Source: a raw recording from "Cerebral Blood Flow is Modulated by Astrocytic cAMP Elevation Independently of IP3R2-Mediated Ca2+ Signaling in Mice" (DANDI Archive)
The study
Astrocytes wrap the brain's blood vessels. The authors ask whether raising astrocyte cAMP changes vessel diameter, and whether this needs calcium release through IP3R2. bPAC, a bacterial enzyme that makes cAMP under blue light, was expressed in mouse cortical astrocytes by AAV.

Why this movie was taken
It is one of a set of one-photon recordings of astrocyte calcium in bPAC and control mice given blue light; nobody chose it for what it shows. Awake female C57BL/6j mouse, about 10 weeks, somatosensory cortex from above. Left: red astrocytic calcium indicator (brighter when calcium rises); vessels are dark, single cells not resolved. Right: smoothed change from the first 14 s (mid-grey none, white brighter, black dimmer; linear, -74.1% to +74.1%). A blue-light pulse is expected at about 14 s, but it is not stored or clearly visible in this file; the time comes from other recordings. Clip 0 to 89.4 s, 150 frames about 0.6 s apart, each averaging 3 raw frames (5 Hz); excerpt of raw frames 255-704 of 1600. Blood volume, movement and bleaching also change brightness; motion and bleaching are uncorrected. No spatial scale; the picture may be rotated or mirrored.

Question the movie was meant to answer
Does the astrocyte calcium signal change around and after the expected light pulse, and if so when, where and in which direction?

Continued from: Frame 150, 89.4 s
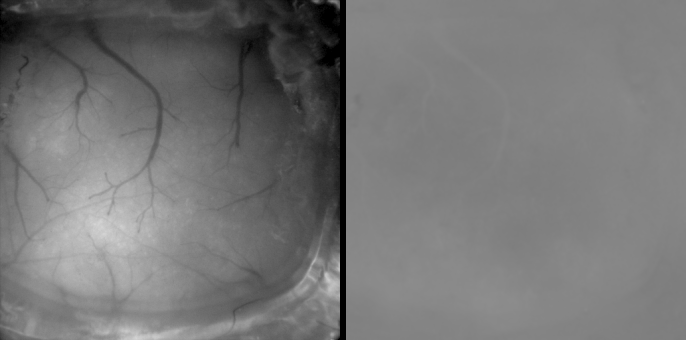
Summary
Cortical astrocytes form a continuous sheet around the pial vessels, and their pooled signal reports calcium mixed with blood volume, movement and light. In other work, Gq–IP3 signalling through IP3R2 releases their calcium; cAMP is a separate messenger that bPAC makes under blue light. The sheet began near baseline, rose by about a tenth at 9.6 s, and was within 1 to 3% of neutral by 12.0–13.8 s.

At 14.4 s an even flash of about a tenth, margins included, marked the blue light. By 15.0–15.6 s the far margins were falling while the cortex kept rising, most around the lower branches of the large pial trunk. The signal peaked near 16.2 s, beyond the display limit of about 74% in the strongest tissue. It fell quickly to about 26% there by 22.2 s, then slowly, nearing baseline by 65–75 s. No travelling wave or second large release appeared; small shared swings came at about 40, 49 and 87 s. Pale traces along two pial vessels came and went, without a visible calibre change.

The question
The movie largely answers this. The signal clearly rises at the expected pulse: compare 13.8 s with 14.4 s (flash) and 15.0–19.2 s (response). The change is an increase over the whole cortex, greatest around the trunk's lower branches, strong around the neighbouring pial vessel and near the opposite cortical edge, weakest in the tissue across the trunk. It peaks about 2 s after the light starts, about a second after the leak has ended, and lasts roughly a minute (still raised at 42.6 s, near baseline at 75.0 s). A late dip of up to about 6% near 81 s is within baseline swings and bleaching.

Two control mice given a 1 s blue pulse show only the flash, and three other recordings of bPAC mice show a similar rise. Stray light, indicator photoactivation and light-evoked arousal are therefore poor explanations, and bPAC-driven calcium is the likeliest. How cAMP reaches calcium stays open. In cultured astrocytes a light-driven Gs receptor raises calcium through adenylate cyclase, phospholipase C and released ATP (PMC4169180); whether IP3R2 is needed here is not tested.

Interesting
1. The decay has two phases, a fast fall with a time constant of about 2 s and a tail of tens of seconds. The tail could be calcium release sustained by lingering cAMP or PKA activity, or partly slow drift in blood and light. The phases are clear; the cause is not. Compare IP3R2-knockout mice and block PKA.

2. The strongest and earliest response includes the tissue that was brightest at rest. More indicator alone should not raise a fractional change, so local bPAC expression, blue-light intensity or astrocyte responsiveness may differ. A second recording of the same animal repeats the pattern closely, so it is a stable feature of this cortex or its lighting. Map the light and, by histology, both expressed proteins.

3. The late pale traces mark the trunk and its neighbouring pial vessel more than the third large pial vessel (89.4 s). All three had dark traces at 19.2 s. The trunk's shadow grew shallower without growing narrower, and a control mouse shows similar traces, so bleaching, focus or movement is likelier than constriction. Motion-corrected diameter measurements with labelled plasma and artery–vein identification would test it.

